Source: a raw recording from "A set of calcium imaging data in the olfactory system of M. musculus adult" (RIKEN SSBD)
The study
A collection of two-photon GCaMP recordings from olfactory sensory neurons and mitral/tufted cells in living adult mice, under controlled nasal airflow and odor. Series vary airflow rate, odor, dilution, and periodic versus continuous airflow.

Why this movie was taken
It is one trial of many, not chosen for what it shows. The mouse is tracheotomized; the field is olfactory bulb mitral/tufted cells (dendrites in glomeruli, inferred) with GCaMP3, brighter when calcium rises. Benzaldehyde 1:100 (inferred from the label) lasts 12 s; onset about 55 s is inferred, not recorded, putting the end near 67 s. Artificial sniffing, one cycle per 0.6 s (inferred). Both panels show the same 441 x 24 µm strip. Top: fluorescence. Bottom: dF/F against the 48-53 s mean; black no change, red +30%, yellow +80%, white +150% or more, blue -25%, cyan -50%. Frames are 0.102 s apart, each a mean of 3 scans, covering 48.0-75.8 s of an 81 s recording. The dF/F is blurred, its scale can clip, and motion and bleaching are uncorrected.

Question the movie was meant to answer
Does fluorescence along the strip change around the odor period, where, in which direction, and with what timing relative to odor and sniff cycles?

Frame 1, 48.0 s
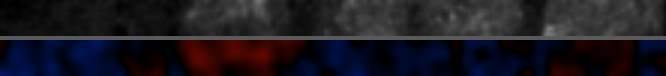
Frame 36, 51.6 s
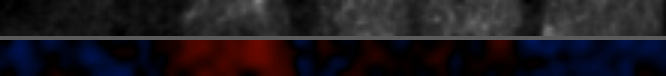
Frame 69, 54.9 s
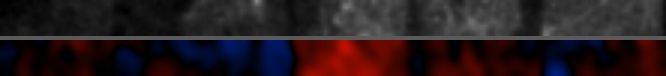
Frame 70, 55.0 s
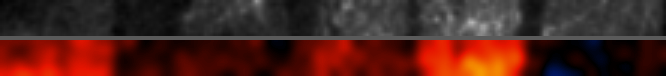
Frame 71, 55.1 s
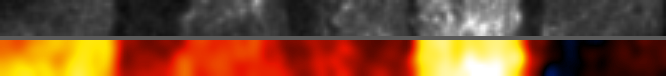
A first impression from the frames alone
Benzaldehyde silences the only two strongly airflow-driven glomeruli and leaves almost no sniff rhythm in them. Seen: before odor only these two swing about 11-12% either side of their means each 0.6 s. During odor they fall about 32% and 24% and their rhythm drops below about 1%, while units on both sides pulse strongly. Established: sensory neurons can respond to airflow, and bulbar interneurons inhibit mitral/tufted cells. Inference: odor replaces an airflow code with an odor code, through lateral or intraglomerular inhibition or through reduced airflow input. The loss of rhythm argues against focus drift. That every airflow follower in the strip is suppressed could be chance with only two units.

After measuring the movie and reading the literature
An odor briefly excites, then quiets, airflow-driven glomeruli
In one recording from a mouse smell center, the two units that pulsed most strongly with odorless air flared for about half a second when benzaldehyde was inferred to arrive, then went almost quiet and stayed dim for at least 8 seconds after it ended, while neighboring units pulsed with each sniff.

What is missing comes first: no repeat, blank-odor trial, sensory-axon imaging or inhibition block was available, so cause is untested and all counts come from one odor presentation.

Four large glomeruli, a dim stretch and a small unit lie along this strip of mouse olfactory bulb. Before odor, two glomeruli (G1, G2) pulse with each 0.6 s artificial sniff, by 11.9% and 11.4%, about 0.1 s apart. During benzaldehyde they drop by 31% and 24%, and their rhythm shrinks to 0.75% and 0.36%. None of 16 odor cycles reaches their smallest earlier swing, while all 16 do in each of the other four regions. The reader's measurements are confirmed.

The account is incomplete. The odor first excites both glomeruli, to 1.9 and 1.55 times their pre-odor mean, above any earlier sniff peak; they pass below their lowest earlier trough only near 56.1 s. Suppression continues after odor: they are still 27% and 18% down at the end, with a weak rhythm returning. Meanwhile the third glomerulus, with little rhythm before, keeps pulsing; lingering odor could explain both (inference). And not every airflow follower is suppressed: 2 of 2 strong ones are, but the far-left stretch follows airflow weakly and reliably and is excited.

Averaging does not produce this. Three-scan means cut a sniff rhythm by about 5% everywhere, and small tiles show no hidden local rhythm. The strip slides by up to 6 um, but moving the regions does not matter; a small focus share in the late mean is not excluded. Percentages depend on display offset.

Missing pulses might account for much of the mean drop, but the test is weak: predictions change with the decay fit, and for G1 the longest fit falls below the measurement.

Loss of sensory drive after an initial burst (47%) and inhibition within the bulb (43%) are nearly tied. Published imaging, where suppressed M/T calcium nearly always came with reduced glutamate, tips the balance slightly. Two neighbors stay raised after odor, so lasting inhibition from them remains possible.

The nearest opened paper, PMC8059884, already shows suppressed and biphasic glomeruli. Clean-air following and sensory-neuron inhibition are also in print, and detecting suppression depends on baseline activity. What is left is that the two strongest clean-air followers here lost that rhythm. The probable source, Iwata et al. 2017, could not be read. A rule that odor turns off airflow-driven glomeruli is not supported by two units and a counterexample.

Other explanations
1. Bulbar inhibition (intraglomerular feedforward or lateral) silences M/T dendrites while airflow input continues. For: strongly driven neighbors, suppression after about 1 s; G3 and G4 stay raised after odor (+36 to +43% and +20 to +32%), so the lasting suppression does NOT count against it; sparse lateral inhibition is published (PMC6367436). Against: only the published glutamate result. About 43%.
2. Valve or flow change at odor switching. Against: neighbors keep 1.67 Hz, G3 pulses on after odor, no comparable G1/G2 transient at odor end. Flow was not recorded and no blank trial exists. About 6%.
3. Focus drift, motion or bleaching. Against: onset within 1 s, glomerular borders, neighbors gain rhythm, ROI shifts harmless. For: the strip slides, and image structure correlates with pre-odor less well later (G1 0.98 to 0.63-0.71, G2 0.96 to 0.50-0.69), so a small share in the late mean is possible. About 2%.
4. Display or offset artefact: changes percentages, not the effect, which appears in both panels. About 2%.
Why suppression lasts: residual benzaldehyde is plausible because G3 keeps a new rhythm; a lasting network or receptor state is not excluded.

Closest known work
Nearest opened (passages): PMC8059884: glutamate onto M/T dendrites in mice; pure suppression in 7.2% and biphasic excitation plus suppression in 3.5% of 748 glomerulus-odor pairs; M/T calcium suppression nearly always with glutamate suppression. Same: suppressed and biphasic glomeruli. Left as new: only that the two here were the strong clean-air followers and lost that rhythm.
PMC6597857: artificial inhalation; 9.5% of superficial tufted cells respond to clean air; detection of inhalation-linked suppression depends on baseline activity, which may explain part of the apparent link.
PMC3027679: tracheotomized rats; nasal airflow makes some M/T cells follow respiration. Differs: single units, rat.
PMC7378796: sniff locking in sensory neurons and M/T cells, with inhibitory odor responses.
PMC7335155: antagonism and inhibitory responses in sensory neurons; mixtures, not odor against airflow.
PMC6367436: sparse lateral inhibition. PMC5719977: mitral cells adapt to continuous odor.
Not read: Iwata 2017, Inagaki 2020 (titles only).

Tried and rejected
- Motion, focus, repeated frames, black clipping, ROI placement: rejected as main causes.
- Averaging: 3-scan means (0.102 s) cut a 1.67 Hz rhythm by only about 5%, in all regions; ROI averaging does not hide local rhythm (10 um tiles during odor: G1 mean 1.75%, max 4.1%; G2 0.7%, max 1.1%); no rhythm at another frequency from 0.8 to 4.6 Hz. The excerpt (48-75.8 s of 81 s) limits the recovery seen and gives only 7 s of baseline; it cannot create the loss.
- 'Every airflow follower is suppressed': rejected.
- My earlier claim that lasting silence argues against lateral inhibition: withdrawn, G3 and G4 stay raised.
- My earlier claim that missing pulses account for the whole drop: reduced to possible.
- Onset burst as light from far-left: unlikely, the unit between rises more slowly.
- Onset order: far-left and G3 cross threshold at 55.03 s, G1 and G2 one frame later; too coarse for cause.
- Unbounded registration jumped by up to 228 px when brightness changed; replaced.
- An eleventh search was refused.

